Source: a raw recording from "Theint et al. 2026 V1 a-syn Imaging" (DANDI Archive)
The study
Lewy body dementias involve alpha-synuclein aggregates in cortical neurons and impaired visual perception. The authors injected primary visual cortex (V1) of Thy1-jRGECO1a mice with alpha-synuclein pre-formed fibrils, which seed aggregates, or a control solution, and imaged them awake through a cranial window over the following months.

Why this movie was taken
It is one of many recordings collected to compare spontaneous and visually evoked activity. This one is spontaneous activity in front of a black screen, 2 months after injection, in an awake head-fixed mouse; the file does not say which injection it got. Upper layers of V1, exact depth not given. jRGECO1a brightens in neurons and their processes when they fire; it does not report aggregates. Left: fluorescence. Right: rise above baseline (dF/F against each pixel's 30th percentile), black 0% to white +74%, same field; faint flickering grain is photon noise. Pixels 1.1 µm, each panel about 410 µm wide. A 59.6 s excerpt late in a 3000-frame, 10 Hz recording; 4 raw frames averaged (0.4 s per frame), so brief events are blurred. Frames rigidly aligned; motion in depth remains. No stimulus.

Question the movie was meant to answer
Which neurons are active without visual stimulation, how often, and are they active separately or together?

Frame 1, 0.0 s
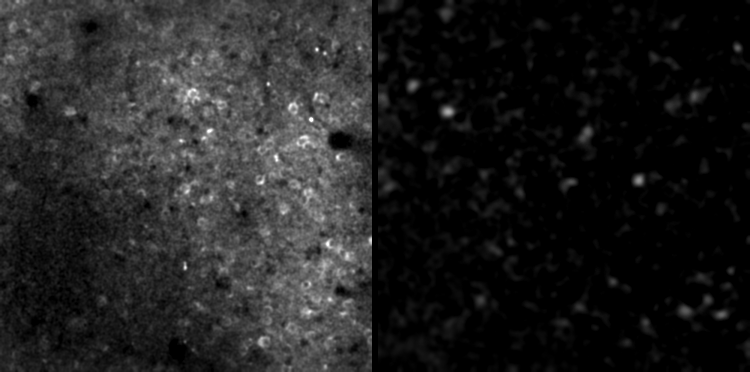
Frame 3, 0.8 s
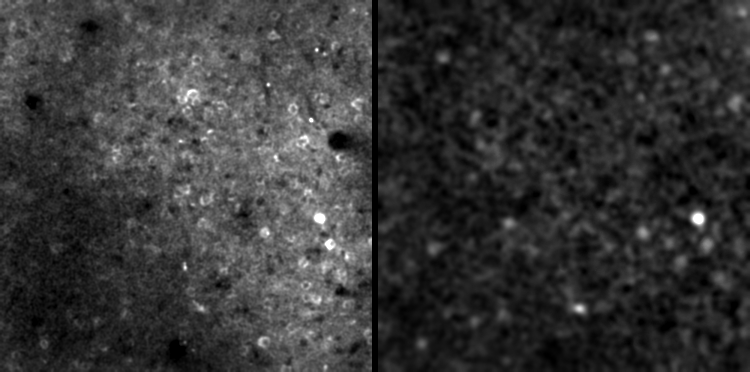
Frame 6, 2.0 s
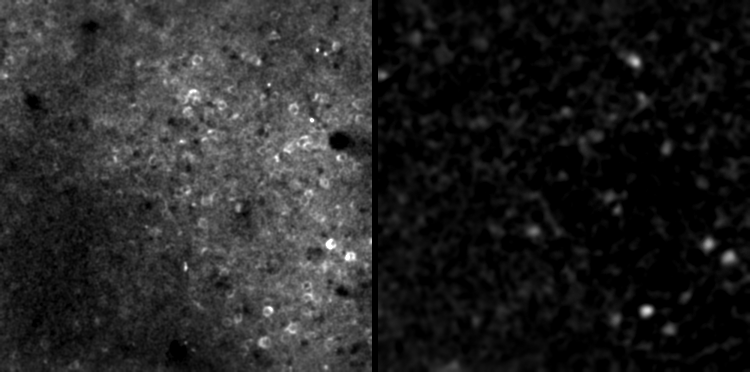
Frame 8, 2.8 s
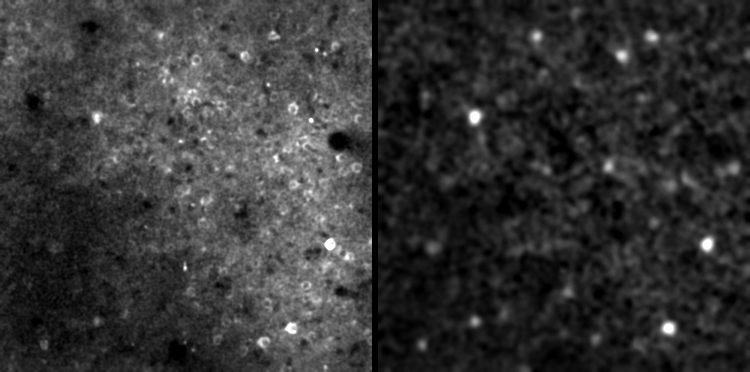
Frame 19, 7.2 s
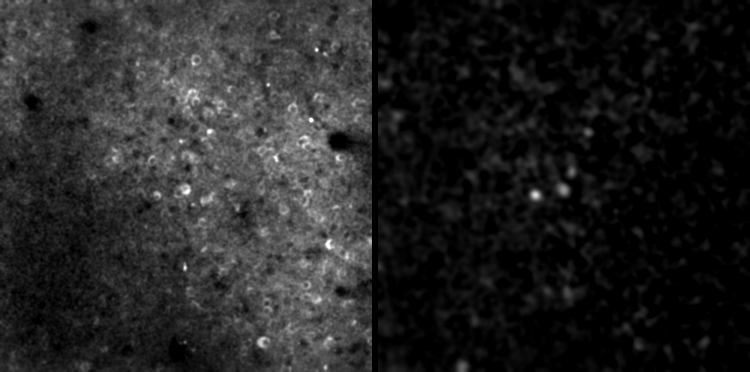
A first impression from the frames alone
A four-cell co-activation pattern repeats early, then its members fire apart. Seen: the same four positions are bright at 1.6 s and again at 10.0 s. Three of them (all but the upper neuron) are also raised, more weakly, at 6.8 s. Later they appear in other company: the small upper cell stands out at 23.6 s, the upper neuron bursts at 27.6 and 57.6 s, and the right-of-centre cell at 30.4 and 56.0 s, without the full set. The notes linked only two of these cells and did not list this set among recurring groups. Inference: a small ensemble may be recruited repeatedly for about 10 s, with its strongest member optional, and then dissolve, as short-lived facilitation or a transient brain state could produce. Recurring ensembles are known in mouse visual cortex; transient membership within one minute would be the interesting part. Two full repeats are few, and the same four cells could share one focal step.

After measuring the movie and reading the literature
Four scattered visual-cortex neurons light up together twice
Four well-separated sites in a mouse's visual cortex brightened together at 1.6 s and again at 10.0 s, two full repeats in one minute, and although this is hard to put down to chance, similar repeats occur in other recordings and two events cannot show that the group formed and then dissolved.

What cannot be tested comes first. The claim that the group forms and dissolves needs many co-activations over the full 3000 frames, a depth measurement and behaviour; none is available here. The clip begins at raw frame 2238, so 'early' is an accident of excerpting. The injection group is unknown, so nothing follows for alpha-synuclein.

What is seen: four sites scattered down a V1 field light up together in 2 of 150 frames, at 1.6 and 10.0 s, by 0.41 to 1.27 dF/F after neuropil subtraction (z 4.9 to 13). Two are clearly ring-shaped somata; one may be a dendrite. The 6.8 s event is weaker: B peaks while C and D decay from slightly earlier peaks. The reader's later solo events are correct.

The coincidence looks neural. No frames repeat, A more than doubles, and shapes are kept. Inert specks and focus-like components track the sites poorly, although the two frames are slightly more alike than usual elsewhere (95.5th percentile). Averaging 0.4 s hides order but cannot create co-occurrence at separate sites.

Chance is an unlikely but not excluded explanation. With all four sites correctly detected, the two frames share five sites, joint largest in the clip, reached in 1.25% of rate-preserving shuffles. When duplicate removal put D on a neighbour, movie-wide significance was lost (p=0.93).

Did the group then dissolve? The evidence is divided. The full set never returns in the remaining 49 s, and C and D are never joint again. But partial sets return in three later epochs, four frames against 1.1 expected (p=0.017). Outside the selected epochs, mean r is 0.162, above shifted traces (p=0.006) and above random four-site sets (p=0.008). Much of this is the A-B pair; without it, nothing significant remains after frame 29 (p=0.12). Two random events fall this close together 22% of the time, and repeats are not concentrated at short lags in 0 of 5 movies (i.e. none shows an excess).

Recurring sets of at least three sites exceed shuffles in 4 of 4 other movies at moderate threshold, but in only 1 of 4 at the strictest. The same cells could not be followed, as no field matched.

Recurring spontaneous ensembles in awake mouse V1 are established, some stable and some limited to a session (PMC8376248). Only seconds-scale loss of membership would be new, and it is not shown. The source paper could not be opened. My inference is ordinary recurring co-activity, about 75%; transient recruitment stays at about 10%.

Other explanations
1. Short-lived group recruited for about 10 s, then dissolved: about 10%. For: no full repeat in the last 49 s; C-D never joint again; both full events fall in the first 26 frames (2.2% by random placement, chosen after the fact); no significant link after frame 29 once A-B is removed. Against: only 2 full events; partial sets return in 3 later epochs; 0 of 5 movies show excess short-lag repeats.
2. Chance coincidence picked out by scanning: about 12%. For: the set was found by eye; movie-wide significance is lost when D is mis-sited (p=0.93). Against: movie-wide p=0.0125 with all four sited; held-out correlation p=0.006-0.008.
3. Shared focal step or motion: about 3%. For: frames 5 and 26 are slightly alike outside active sites (r=0.05, 95.5th percentile), one speck at z 2.7. Against: A rises by 135-140%, focus-like components correlate with A-D at only -0.25 to 0.12, shapes are kept. No depth measurement exists, and those components each hold under 3% of variance.
4. B is a dendrite of A: not supported, since amplitude ratios invert (B 0.61 with A 0.35 at 23.6 s; A 1.08 with B small at 57.6 s). B may still be a process of an unseen cell, which would also matter because A-B carries most of the residual correlation.

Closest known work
Nearest opened: PMC8376248. Awake mouse V1 layer 2/3; spontaneous coactive ensembles exceed circular-shift surrogates; about half are stable over weeks, others appear in one session only. Same: recurring co-active subsets without a changing stimulus, same kind of null. Different: GCaMP6, blue screen, far more data, and 'transient' means between sessions. Left as new: only seconds-scale loss of membership, which is not demonstrated here.
PMC8643497 (opened): fibril-seeded mice, S1; whisking-associated correlations raised, stationary ones unchanged. Different area, seeding and analysis.
PMC9197391 (not opened; abstract): slice mechanisms of V1 ensemble formation; bears on facilitation only.
PMC5946730 (not opened; abstract): locomotion and V1 activity in darkness; bears on brain state.

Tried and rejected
- Circular shift alone ignores shared population rate; redone with a shuffle fixing cell and frame totals and with jitter of +-4.8 s.
- Many repeats at frames 1, 42 and 64 were suspected of coming from neuropil subtraction. With regressed neuropil and a raw dF/F floor of 0.25, frame 1 left the listed top pairs; the 42, 64, 97 and 133 overlaps remained. In a check those other sets hold together outside their selected frames better than this one does.
- Against this set: 3 shared sites and movie-wide p=0.93 when duplicate removal mis-sites D. Those site traces give held-out r 0.045, p=0.18, not a fair test since D is the wrong cell.
- Against generality: movie-wide maximum overlap not significant in rec_16235979 (p=0.89) or rec_16236156 (p=0.0975) in a check, nor in rec_16235951 in a check (p=0.0675).
- Short-lag excess in rec_16235979 and rec_16236156 (p<=0.0025) vanished when each cell's own bursts were kept.
- Field match to rec_16235979: none (peak r 0.08).
- Processing: the 4-frame (0.4 s) averaging can merge events up to 0.4 s apart, so order or exact synchrony is untestable; it cannot create co-occurrence at separate sites. The percentile baseline and display scaling were avoided by measuring the fluorescence panel. Excerpting could produce the impression of 'early then gone', since the clip starts at raw frame 2238 and what preceded is unseen.

